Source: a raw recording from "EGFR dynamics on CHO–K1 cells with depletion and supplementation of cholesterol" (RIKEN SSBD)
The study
Single EGF receptors tagged with GFP (EGFR-GFP) are filmed in living CHO-K1 (Chinese hamster ovary) cells to examine how membrane cholesterol affects the receptor's lateral diffusion and clustering. Control and cholesterol-depleted cells are filmed with and without EGF; cells given cholesterol back are filmed with EGF only. Each movie is a different field, so they are not before-and-after pairs.

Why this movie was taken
It is one recording of the depleted, EGF-stimulated condition. Cells had 1 hour of methyl-beta-cyclodextrin (MbCD, dose unknown), which removes cholesterol. EGF dose and timing are unknown; addition is inferred to precede the clip. Single-channel TIRF shows the membrane facing the glass. Grey is GFP; a spot on a cell may be one receptor or several unresolved ones, and spots outside cells may be background particles. The field is 55 µm across (0.072 µm per pixel); 30 frames at 30 per second, about 1 s (archive values, not confirmed by the file). Each frame is spatially smoothed, without time averaging or bleaching correction. Contrast is fixed within this movie, so brightness cannot be compared between movies. Fine grain and faint lines are probably camera noise.

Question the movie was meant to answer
How are EGFR-GFP spots distributed, and how do they move and change in brightness over about a second, in cholesterol-depleted cells given EGF?

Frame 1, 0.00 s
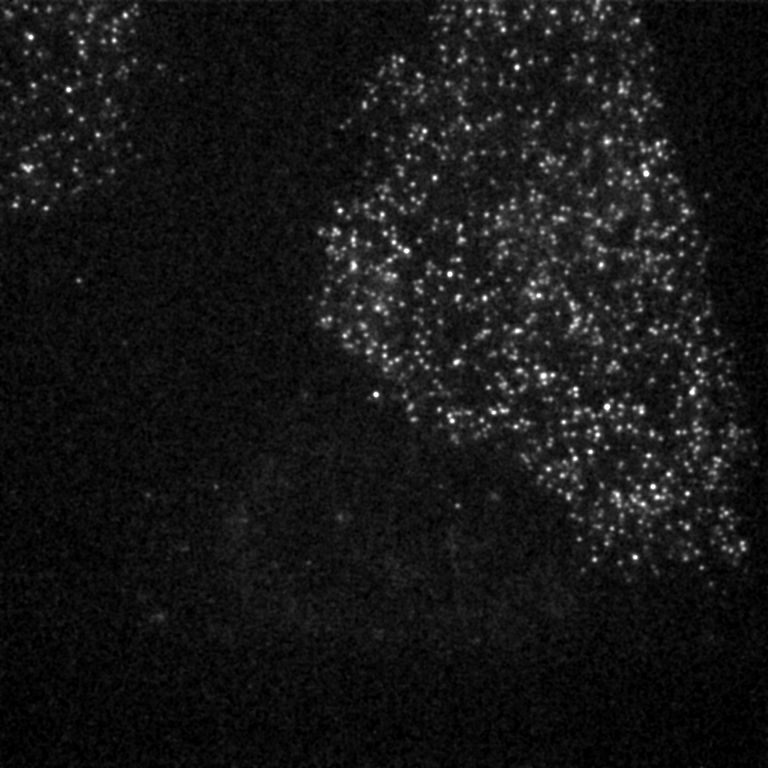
EGFR is a single-pass receptor tyrosine kinase that diffuses in the plasma membrane. From other work, EGF binding opens its extracellular domain and favours dimers and larger clusters, whose tails cross-phosphorylate, recruit adaptors and feed endocytosis; diffusion usually slows. CHO cells make little or no EGFR of their own, so the tagged receptors should dominate. Cholesterol orders lipids and influences how receptors meet, but MbCD can also disturb cortical actin and coated pits, so a mobility change would not prove a raft effect. The coming second tests how freely receptors move and how stably they stay together.

Here the basal membrane of one large cell, and part of a neighbour, carries hundreds of discrete EGFR-GFP spots, so depletion and EGF have not gathered the receptor into a few large patches. Spots are crowded in some places and sparse in others, perhaps reflecting uneven adhesion to the glass as well as receptor distribution. Most are dim, and a minority are several times brighter: probably dimers, clusters or receptors in pits or endosomes close to the membrane, though chance overlap is likely at this density. The faint haze below the large cell may be a cell expressing little receptor. One frame cannot reveal mobility, EGF occupancy or the effect of depletion.

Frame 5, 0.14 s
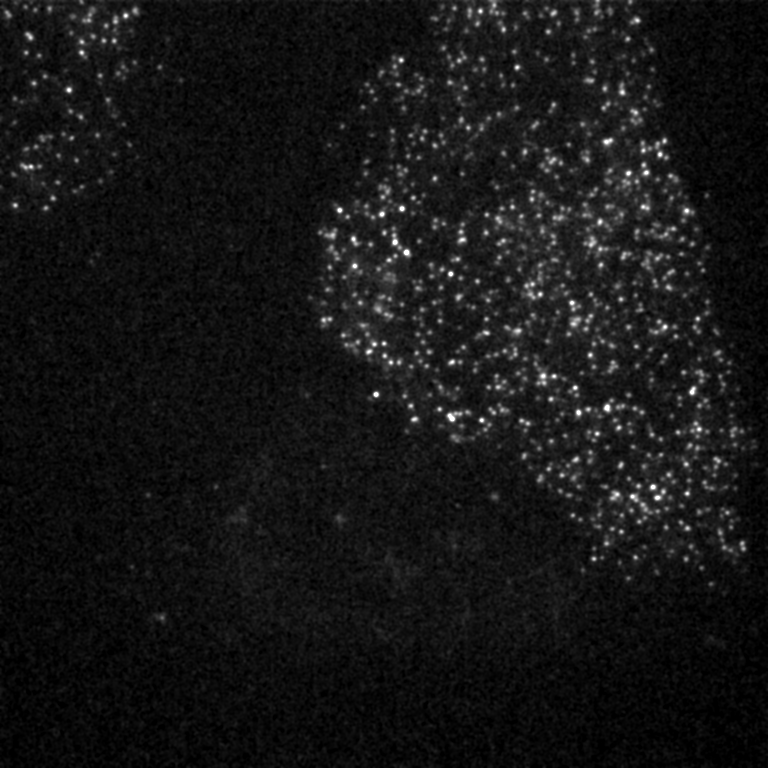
Over 0.14 s most receptors that stay visible, dim as well as bright, hold their place, and what changes from frame to frame is mainly their signal. Among the brightest tenth of EGFR-GFP spots at 0.00 s, 78% still have a spot within 0.1 µm at 0.14 s, and among the dimmer half 46%, against about 2% expected by chance. A receptor diffusing at 0.1 µm²/s, a plausible value from other work in CHO cells (PMC6650801), would typically move about 0.24 µm in this time. The dim spots that are lost do not turn up in excess a few tenths of a micrometre away, so most seem to fade rather than travel, though fast receptors would blur out and be missed. Holding this briefly shows slow motion, not permanent immobilisation; ligand-bound clusters, coated pits or cortical actin could cause it.

Brightness is less stable than position. One bright mid-cell spot fades after 0.07 s, and another halves at 0.10 s and is back by 0.14 s, while others near the cell's inward-facing edge brighten. Receptors meeting and parting could do this, but so could GFP blinking, bleaching, axial movement or chance overlap. Cell outlines and uneven crowding persist, so there is no large-scale redistribution.

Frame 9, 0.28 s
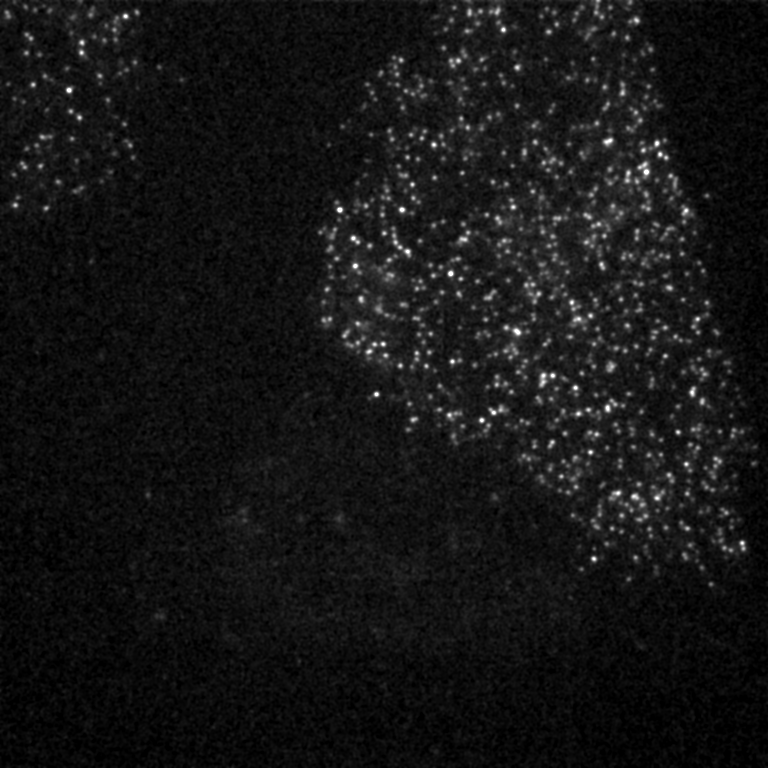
The slow receptors are still held in place, so their confinement has now outlasted several frames. Isolated bright EGFR-GFP spots near the large cell's inward-facing edge, and one in the neighbouring cell, move no more than about 0.1 µm, and many dim receptors around them hold too: 68% of the brightest tenth of spots at 0.00 s, and 41% of the dimmer half, have a spot within 0.1 µm at 0.28 s. This favours anchoring or large, slow assemblies over chance pauses. Similar confinement in both cells argues against a peculiarity of one cell, but does not show that EGF or depletion causes it.

Brightness again changes without matching movement. One of two bright spots near that edge weakens only by 0.28 s, while a mid-cell spot brightens gradually. A spot just below the margin loses nearly half its signal at 0.24 s and recovers at the same place, as expected of GFP blinking or axial movement rather than a receptor leaving. A broader mid-cell spot strengthens around 0.21 to 0.24 s, then weakens: perhaps a brief encounter of receptors, or a vesicle nearing the membrane. Stable clustering is therefore not yet demonstrated.

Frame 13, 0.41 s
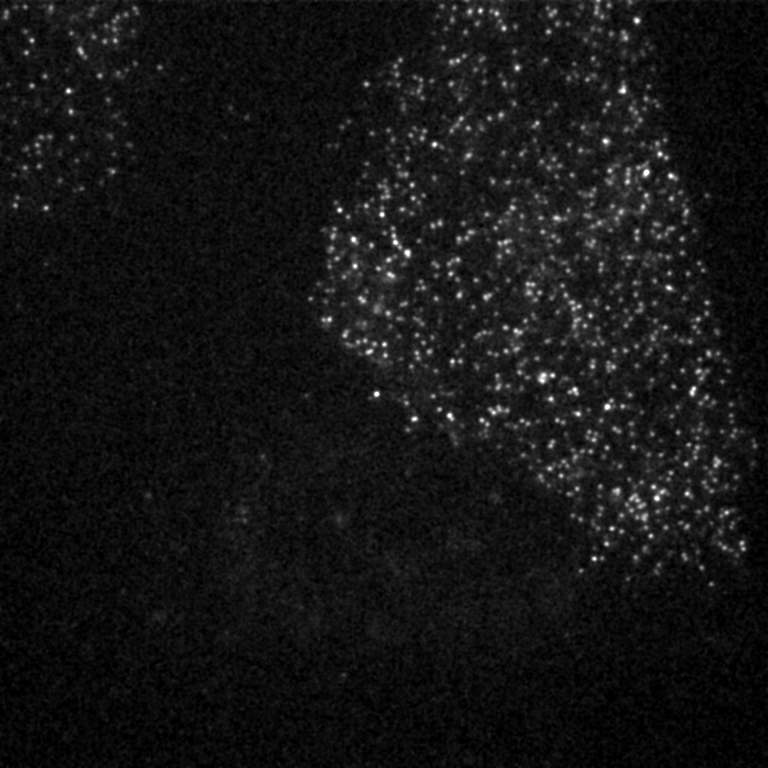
Several receptor sites lose signal without moving, so anchoring is now outlasting brightness. A bright mid-cell EGFR-GFP spot dims over successive frames to near the level of its neighbours, while one closer to the inward-facing edge stays bright until 0.34 s and loses over a third of its signal in one frame, remaining dimmer. Loss in place fits GFP bleaching or blinking at least as well as receptors dissociating and diffusing off, and cannot be read as cluster breakdown.

Signal also returns in place: a spot beside the one that weakened had itself dipped at 0.28 s and is back to its earlier brightness from 0.34 s. In a tight mid-cell group, one member brightens at 0.34 s and lies slightly closer to its partner by 0.41 s, about 0.4 µm away, perhaps as receptors meet within a shared confinement zone, though neighbouring emitters changing brightness could look the same.

The spots that persist, in both cells, still hold within about 0.1 µm, whereas free diffusion at 0.1 µm²/s would typically carry them about 0.4 µm in 0.41 s. Of the dimmer half at the start, about a third still have a spot at the same place.

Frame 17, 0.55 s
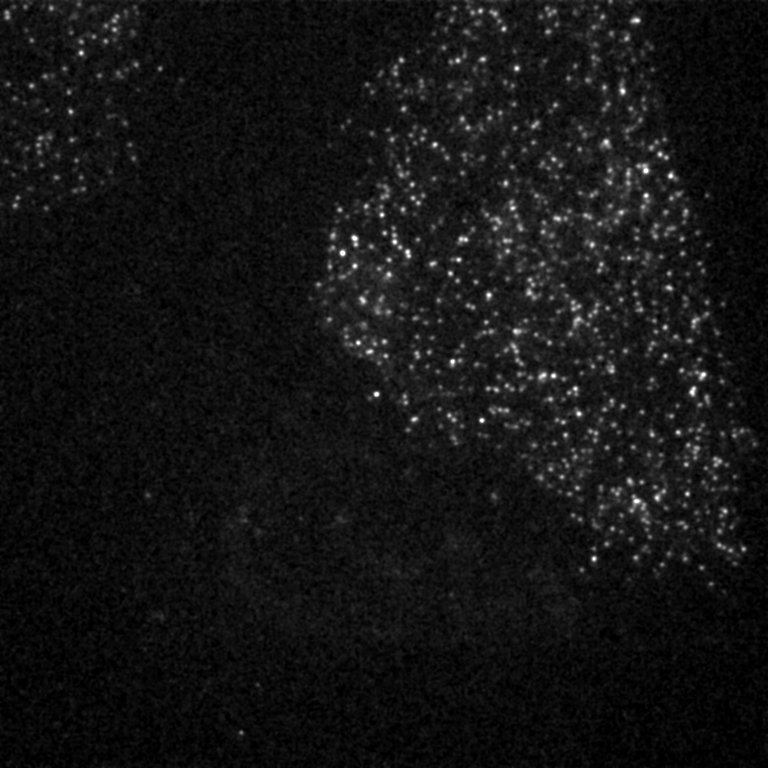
The held receptors keep their positions while their brightness turns over. A short curved row of EGFR-GFP spots near the inward-facing edge keeps its arrangement from 0.41 to 0.55 s even as its brightest member fades, by 0.55 s showing two emitters about 0.35 µm apart. These receptors are probably tethered, perhaps to the same cortical actin or to neighbouring coated pits.

The compact mid-cell group shows at least three close emitters whose signals vary separately. At 0.48 s its right-hand member dims while the lower one is bright; by 0.52 to 0.55 s the right-hand one has recovered within about 0.1 µm and the lower one has faded. Nothing merges, which weakens the earlier suggestion of receptors meeting and favours slow neighbours that blink, or a loose association.

Signal is lost and gained quickly. A bright spot in the lower interior falls to a third over two frames and is nearly gone by 0.52 s, fitting GFP bleaching or blinking, while another near the inward-facing edge builds in place from 0.48 to 0.55 s, by receptor arrival, unblinking or axial approach. A stationary spot also appears on bare glass from 0.48 s, so sudden, immobile signal need not be cellular; the steady spot just below the margin, treated earlier as a receptor, could be a stuck particle.

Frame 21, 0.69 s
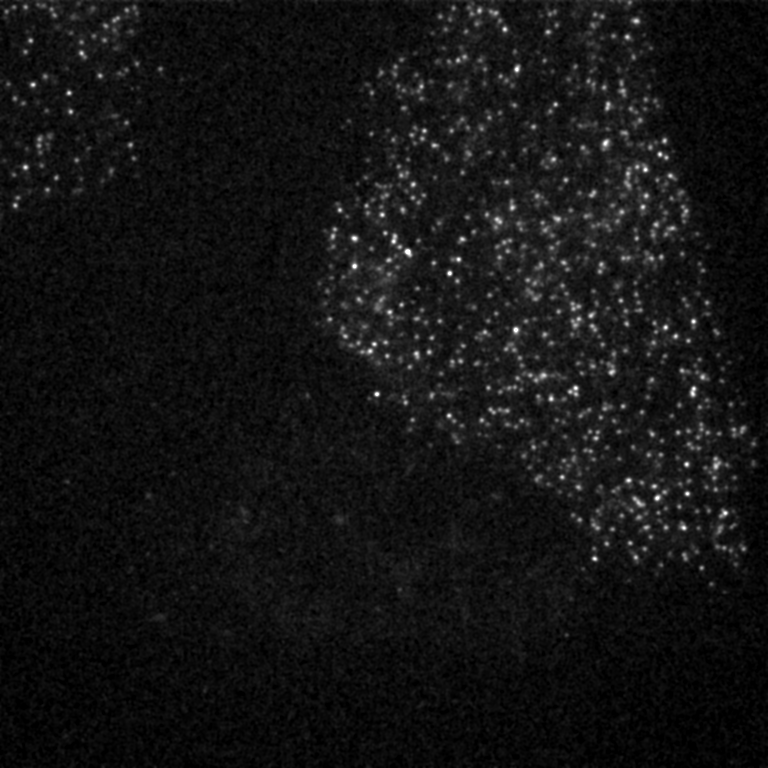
Receptors that stay put keep gaining and losing signal, now in both directions. At the end of the curved row near the inward-facing edge, one EGFR-GFP spot strengthens from 0.59 s and stays bright, while a mid-cell spot changes from dim and elongated to compact and bright by 0.69 s. Neither visibly drifts, so dim receptors may be joining a held site, though unblinking or a closer approach to the glass would look similar.

Loss can be fast: a bright spot near that edge halves between 0.59 and 0.62 s and is gone by 0.66 s, without a bright spot seen moving away, whereas another lower in the cell, brightest at 0.62 s, only weakens by about a quarter and partly recovers. Another mid-cell spot shines for only about 0.1 s. Dissociation followed by diffusion of dim receptors remains possible, but GFP bleaching or blinking is simpler. The spot on bare glass is also gone by 0.62 s, and a second comes and goes, so brief, stationary signals do not require receptor clustering.

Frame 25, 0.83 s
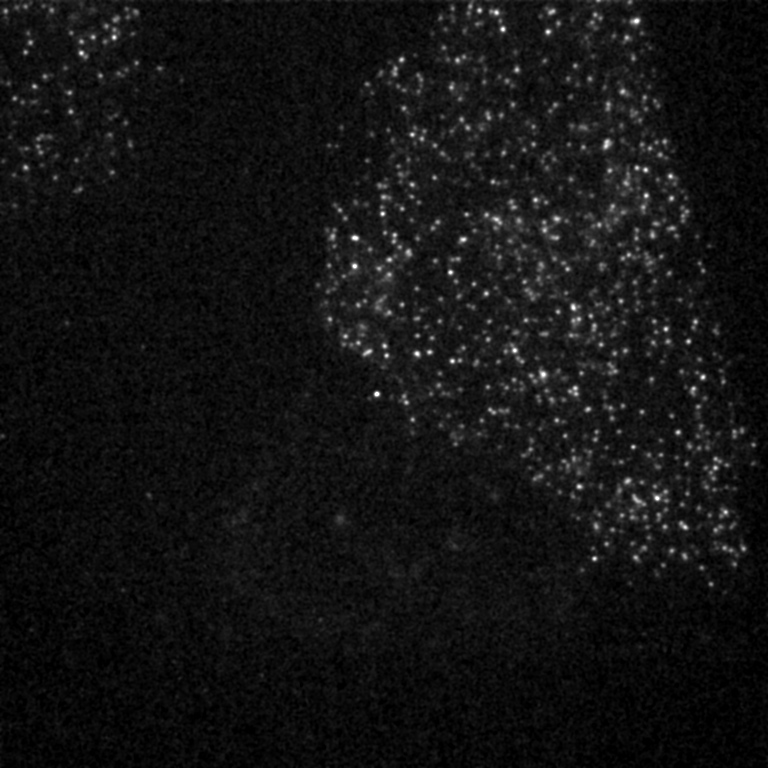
The receptors that brightened in the last interval did not stay bright. The EGFR-GFP spot ending the curved row stays bright to 0.76 s, then dims in place by 0.79 s, and the mid-cell spot that had become compact and bright at 0.69 s loses about a quarter of its signal one frame later and more than half by 0.79 s. This weakens the idea of dim receptors joining a lasting assembly, and favours brief overlap, blinking or bleaching.

Other sites do the reverse. A mid-cell spot within a row of dim receptors brightens from 0.72 s and, despite a dip at 0.79 s, is brighter still at 0.83 s without moving. Near the outer edge, a close pair dims at 0.72 s and one member is back one frame later. Recovery rules out permanent bleaching of all the signal there, and fits blinking, axial movement or a held site that exchanges receptors.

The two isolated bright spots near the inward-facing edge remain in place, though free diffusion at 0.1 µm²/s would typically cover about 0.6 µm since the start, so their confinement now spans most of the recording.

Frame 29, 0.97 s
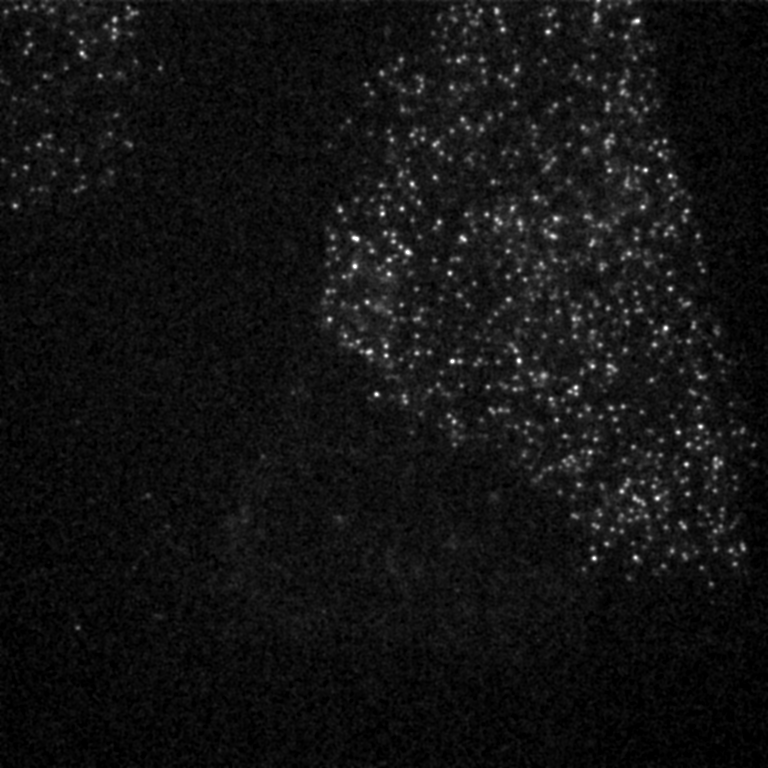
The held receptors still change signal without travelling, so the recording nears its end much as it began. The EGFR-GFP spot ending the curved row, dim at 0.79 to 0.83 s, is bright again at the same place from 0.86 s and stays so, which argues against bleaching as the cause of its dip. A bright mid-cell spot loses about half its signal within one frame of 0.83 s, and another halves in place at 0.90 s and partly recovers by 0.93 s. In a close mid-cell pair, signal shifts from one member to the other while both keep their positions, favouring independent blinking or bleaching of neighbouring emitters over receptors merging.

Another immobile spot appears on bare glass at 0.90 s and persists, so appearance in place alone is not evidence of receptor assembly.

The isolated bright receptors near the edge are still there, and the cell outlines and crowding are unchanged, although signal over the cells has fallen by about a quarter, a steady decline expected of GFP bleaching. Over about a second, then, slow or anchored receptors of all brightnesses blink, fade and return, with no lasting, growing clusters demonstrated. Attributing this to cholesterol loss or EGF needs the other conditions.

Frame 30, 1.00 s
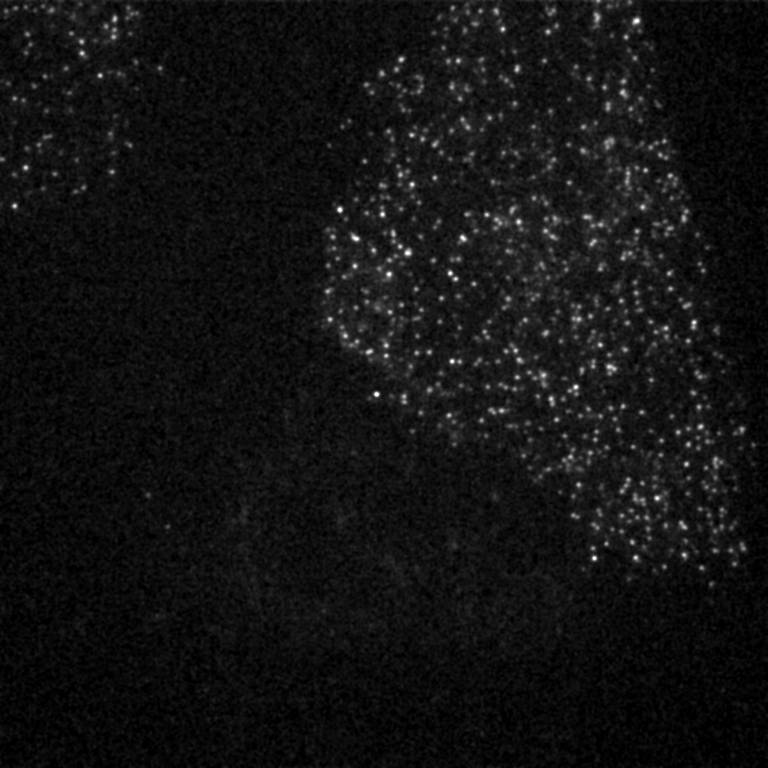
Held receptors change brightness again within this single frame, with no visible travel or regrouping. An EGFR-GFP spot on the large cell's inward-facing margin brightens in place, while a bright one just inside it dims, as does another in the lower mid-cell. A receptor diffusing at 0.1 µm²/s would typically move only about 0.12 µm in one frame, less than a spot's width. Staying put is therefore uninformative here, but losing signal this fast is hard to explain by dissociation and ordinary diffusion; blinking, bleaching or axial movement is likelier.

A second spot also returns about 0.6 µm from a persistent mid-cell one, which stays about as bright. That site had been lit until 0.93 s and dark for one frame, so unblinking there is more probable than splitting, which would need unusually fast diffusion, or a separate arrival.

The immobile spot on bare glass from 0.90 s is gone, so it was brief after all. Several bright edge spots remain, and cell outlines and receptor crowding are unchanged.

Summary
EGFR is a receptor tyrosine kinase that diffuses in the plasma membrane. From other work, EGF promotes its dimerisation, signalling and endocytosis, and slows it, partly by shifting receptors into confined and immobile states linked to clathrin-coated pits (PMC4648588). In these cholesterol-depleted cells, about 950 EGFR-GFP spots dot the basal membrane at 0.00 s, most dim and a minority much brighter. By 0.14 to 0.28 s most spots that stay visible, dim ones included, have held their place. From 0.41 to 0.83 s held sites lose or gain signal without travelling, often within a frame or two, and apparent mergers do not last. By 1.00 s signal over the cells has fallen by about a quarter and clearly bright spots by about a third, probably through GFP bleaching. Many losses are temporary, however: of 71 sudden losses at bright sites, 42 were followed by signal at the same place within about 0.3 s, against about 2% at nearby positions. Blinking, axial movement or held sites that exchange receptors fit this better than bleaching alone. Cell outlines and uneven crowding persist. Coated pits, cortical actin or slow assemblies could hold the receptors, but none is labelled.

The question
Partly answered. Distribution is clear: receptors are discrete, uneven and mostly dim at 0.00 s, with the same overall pattern at 1.00 s. Movement is mostly slow: a spot is found within 0.1 µm of 56% of spots after 0.14 s and of 30% after 1.00 s (about 2% by chance), when free diffusion at 0.1 µm²/s would typically cover 0.24 and 0.6 µm. Lost dim spots leave no excess of displaced ones, so they mostly fade rather than move, though fast receptors may blur out of view. Brightness clearly fluctuates (0.41, 0.59 to 0.62, 0.69 to 0.83 s), but its cause is unresolved. No lasting growth of clusters is evident. In the study's other fields, the 0.14 s figure is 57 to 61% in three with EGF (depleted, control, and cholesterol restored) and 33 and 39% in two without (control and depleted). Slow motion therefore goes with EGF rather than depletion, but one or two fields per condition cannot establish it.

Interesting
1. A site on the large cell's inward-facing margin is bright until 0.48 s, falls by more than half at 0.52 s, fluctuates, and is fully bright again at 1.00 s. It could be a trap that exchanges receptors, or blinking GFP. The recurrence is fairly sure, the cause is not. Test with a more photostable tag, and compare with fixed cells, where exchange should stop.

2. A short curved row of receptors near that edge is recognisable from 0.00 to 1.00 s while its members change brightness; its end spot dims at 0.79 s and returns at 0.86 s. It may follow an actin filament or a line of coated pits. Confidence is low, since chance alignment is possible. Test with two-colour TIRF of actin or clathrin, and against randomised spot positions.

3. Receptor-poor areas within the large cell persist throughout. They could be membrane lifted from the glass or zones that exclude EGFR. Persistence over one second is fairly sure, the cause is unknown. Test with a uniform membrane dye or interference reflection: lifted membrane would lose the dye too, or show a gap.

